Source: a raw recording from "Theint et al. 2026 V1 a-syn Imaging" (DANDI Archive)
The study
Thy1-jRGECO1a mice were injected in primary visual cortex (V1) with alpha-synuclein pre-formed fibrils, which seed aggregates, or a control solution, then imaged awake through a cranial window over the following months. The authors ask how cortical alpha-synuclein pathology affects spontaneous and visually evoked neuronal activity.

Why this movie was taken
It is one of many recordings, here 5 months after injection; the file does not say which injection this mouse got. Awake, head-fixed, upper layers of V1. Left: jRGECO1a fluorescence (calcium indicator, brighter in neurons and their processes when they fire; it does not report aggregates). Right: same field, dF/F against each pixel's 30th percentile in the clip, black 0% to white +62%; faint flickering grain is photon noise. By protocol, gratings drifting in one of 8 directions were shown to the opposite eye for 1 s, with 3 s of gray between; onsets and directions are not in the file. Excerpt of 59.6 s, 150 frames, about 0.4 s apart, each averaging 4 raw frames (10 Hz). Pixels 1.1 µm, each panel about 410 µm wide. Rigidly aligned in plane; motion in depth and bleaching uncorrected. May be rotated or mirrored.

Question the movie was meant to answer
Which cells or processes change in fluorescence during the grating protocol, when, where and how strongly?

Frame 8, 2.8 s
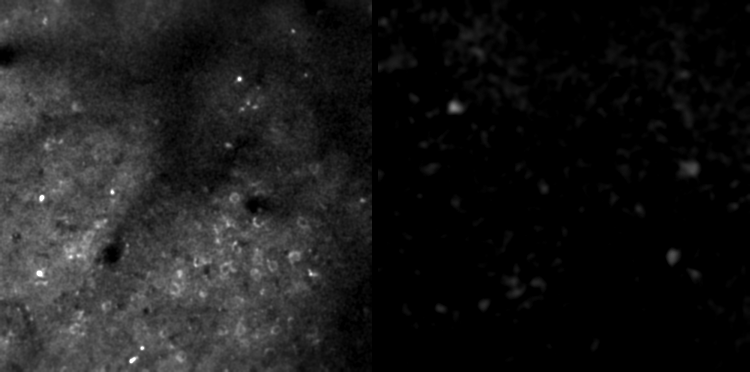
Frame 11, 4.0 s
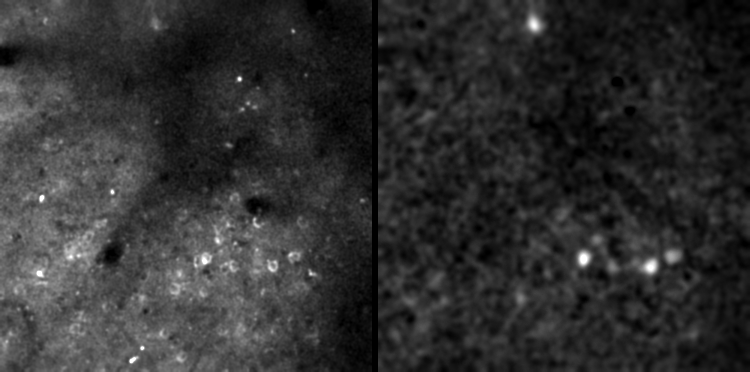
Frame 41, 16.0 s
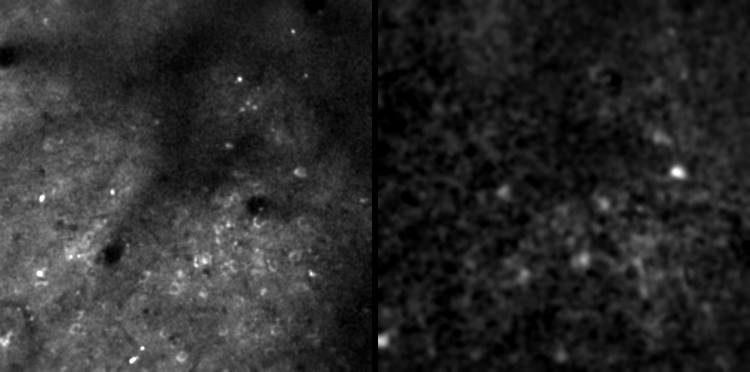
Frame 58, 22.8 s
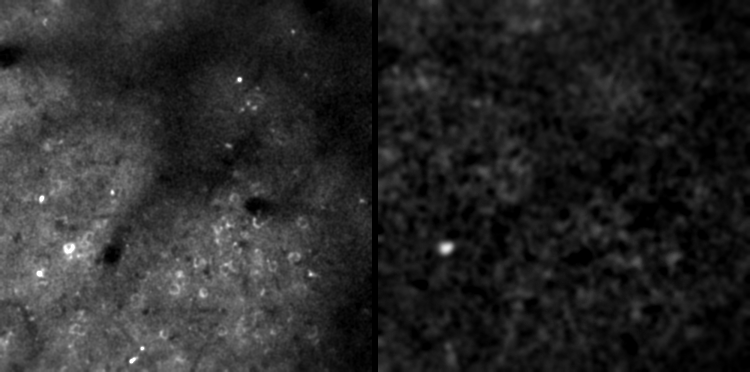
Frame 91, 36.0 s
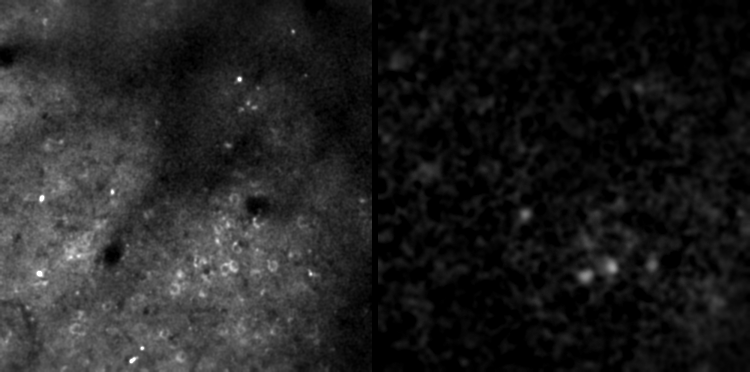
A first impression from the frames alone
A neuron that fires mostly in the neuropil troughs, against the field's 4 s cycle. Seen: by position, the same soma is raised or bright at 2.4-4.0, 6.0-6.8, 22.0, 38.8, 42.4 and 50.0-50.4 s, and faintly at 18.4 s. Nearly all these onsets fall about 2-3 s into the 4 s cycle, when the surrounding neuropil is at or near its minimum. At 42.4 s it is almost the only active structure in the field. The notes list these episodes separately and do not combine them. Inference: this may be one neuron with a consistent opposite phase, such as an offset-responsive or stimulus-suppressed cell released during gray. Because the gratings are regular, it could also be an anticipatory cell firing just before the neuropil volley. The signal rises while neuropil falls, so neuropil contamination cannot produce it. Only about 6-7 episodes exist and onsets are unknown, so chance remains possible.

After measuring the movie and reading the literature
One neuron fires before the field's main response
In a one-minute recording of mouse visual cortex during repeated striped patterns, one of 59 measured spots, a single neuron, tends to fire about a second before the main group of stimulus-timed cells, which may be the known kind of cell that recovers during the gray pause, although the pattern times were not recorded.

The tests that would settle this, alignment to true grating onsets and jittered or omitted gratings, cannot be run: onsets are not in the file. The claim as worded also failed one test. The cell does not fire mostly in neuropil troughs: 53% of its bright frames have below-median neuropil, its brightest moment is inside a volley, and neuropil at its onsets is not significantly low.

What is seen is narrower. The episodes come from one ring-shaped soma, rising up to 65% over 5% noise. The field does not shift, and neighbours follow it weakly at most, one punctum at r = 0.33. The field cycles at 3.97 s, mostly tissue signal rather than screen light.

Of 59 active spots, 27 are locked to the cycle after false-discovery control. Twenty-one form the main group at phase 3.2-4.0 s; only this one falls between 1.2 and 2.8 s, and it leads the main group by 1.1 s (0.67-1.50 s). Its preferred phase agrees in all three thirds of the clip. Counting clear rises, it fires in 8 of 15 cycles, each time with a rise at phase 1.6-2.8 s. With a lower cut some rises do appear early in the cycle, so its quiet window is relative. Significance is moderate: p = 0.0055, q = 0.019, but 0.32 after the stricter Bonferroni correction, and the cell was chosen by eye.

Black-screen movies give no locked cells under the same test. Of three other grating movies, none has a clear counterpart; mouse 458 has five ambiguous candidates.

Processing is unlikely to create it. Averaging four frames blurs timing to 0.4 s but gives the same phase on odd and even frames; locking remains without neuropil subtraction, though subtraction strengthens it. The excerpt is 600 of 1500 raw frames, so chance in a short sample remains, as does slight motion in depth.

The cause is inferred. If the main group marks grating onset, the cell fires in late gray, sometimes into the volley. Stimulus-inhibited cells that ramp up through the interval are common: 17-24% of excitatory visual-cortex cells in the standard paradigms of PMC13496207, which attributes the ramp to recovery, not prediction. PMC10849505 reports similar late-gray cells in primary visual cortex. An offset response, chance and, least supported, anticipation remain open. The source paper could not be opened and the injection is unknown, so nothing here bears on alpha-synuclein. This is one plausible example of a familiar cell type.

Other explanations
1. Spontaneous bursts clustered in phase by chance: about 20%. For: Bonferroni p = 0.32, 8 of 15 cycles, picked by eye, no clear repeat. Against: q = 0.019, three thirds agree, best period 3.98 s, no locked ROI in black-screen movies.

2. Offset response, if the second locked group (about 0.8-1.1 s) marks the grating: about 17%. For: phase zero is unknown and neuropil drops between 1.2 and 1.6 s, just before this cell's rises. Against: 21 locked ROIs sit at 3.2-4.0 s and only 4 at 0.8-1.1 s, so the first is the more natural onset response.

3. True anticipation: about 4%. For: it leads the presumed onset in a regular series. Against: nothing here separates it from recovery, and a published jitter test favours recovery.

4. Artefact (over-subtraction, light leak, axial motion, averaging): about 4%. For: subtraction does strengthen the locking (p 0.013 to 0.007 for the 6 px ROI), and one bright punctum correlates at 0.33. Against: locking remains without subtraction; the cycle swing in a vessel is about 2.4 raw units against about 11 around it; no lateral shift. Small motion in depth is not fully excluded.

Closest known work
PMC13496207 (opened; passages only) is the nearest. Same: passively viewing awake mice, two-photon imaging of layer 2/3, gray intervals between repeated stimuli, and a large class of stimulus-inhibited neurons whose activity rises before the next stimulus (17-24% of excitatory visual-cortex neurons in three paradigms, 43% with extended intervals). Different: 0.2 s audiovisual stimuli, intervals up to 2.5 s in the main paradigms, medial visual area and parietal cortex rather than V1, many trials with known onsets, no fibril study. It rejects the predictive reading using jittered intervals.

PMC10849505 (opened; passages only). Same: mouse V1 layer 2/3, gratings with gray gaps, 'gray responsive' cells, and a population ramping toward the end of gray. Different: trained sequences and 800 ms gaps.

Left as new: only one more possible example, with 3 s gray intervals in a Thy1-jRGECO1a mouse from a fibril study.

PMC8643497 and PMC6181368 were seen in search only, not opened: a striatal alpha-synuclein seeding model, and the Thy1-jRGECO1a mice.

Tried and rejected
Light leak from the screen as the main source of the cycle: the swing scales with tissue brightness and is small inside vessels. Lateral motion: zero shift. Neuropil subtraction as the cause: preference remains without it. Trough-locking as the description: not significant. Other periods: none tested locks this cell more strongly than about 4 s. Frame grid: odd and even frames alone give phases 2.39 and 2.43 s. Complete silence in the first 1.6 s of each cycle, which an earlier draft implied: threshold-dependent, 0-1 cycle at high cuts and several at a low cut. Source paper: sought and unavailable.

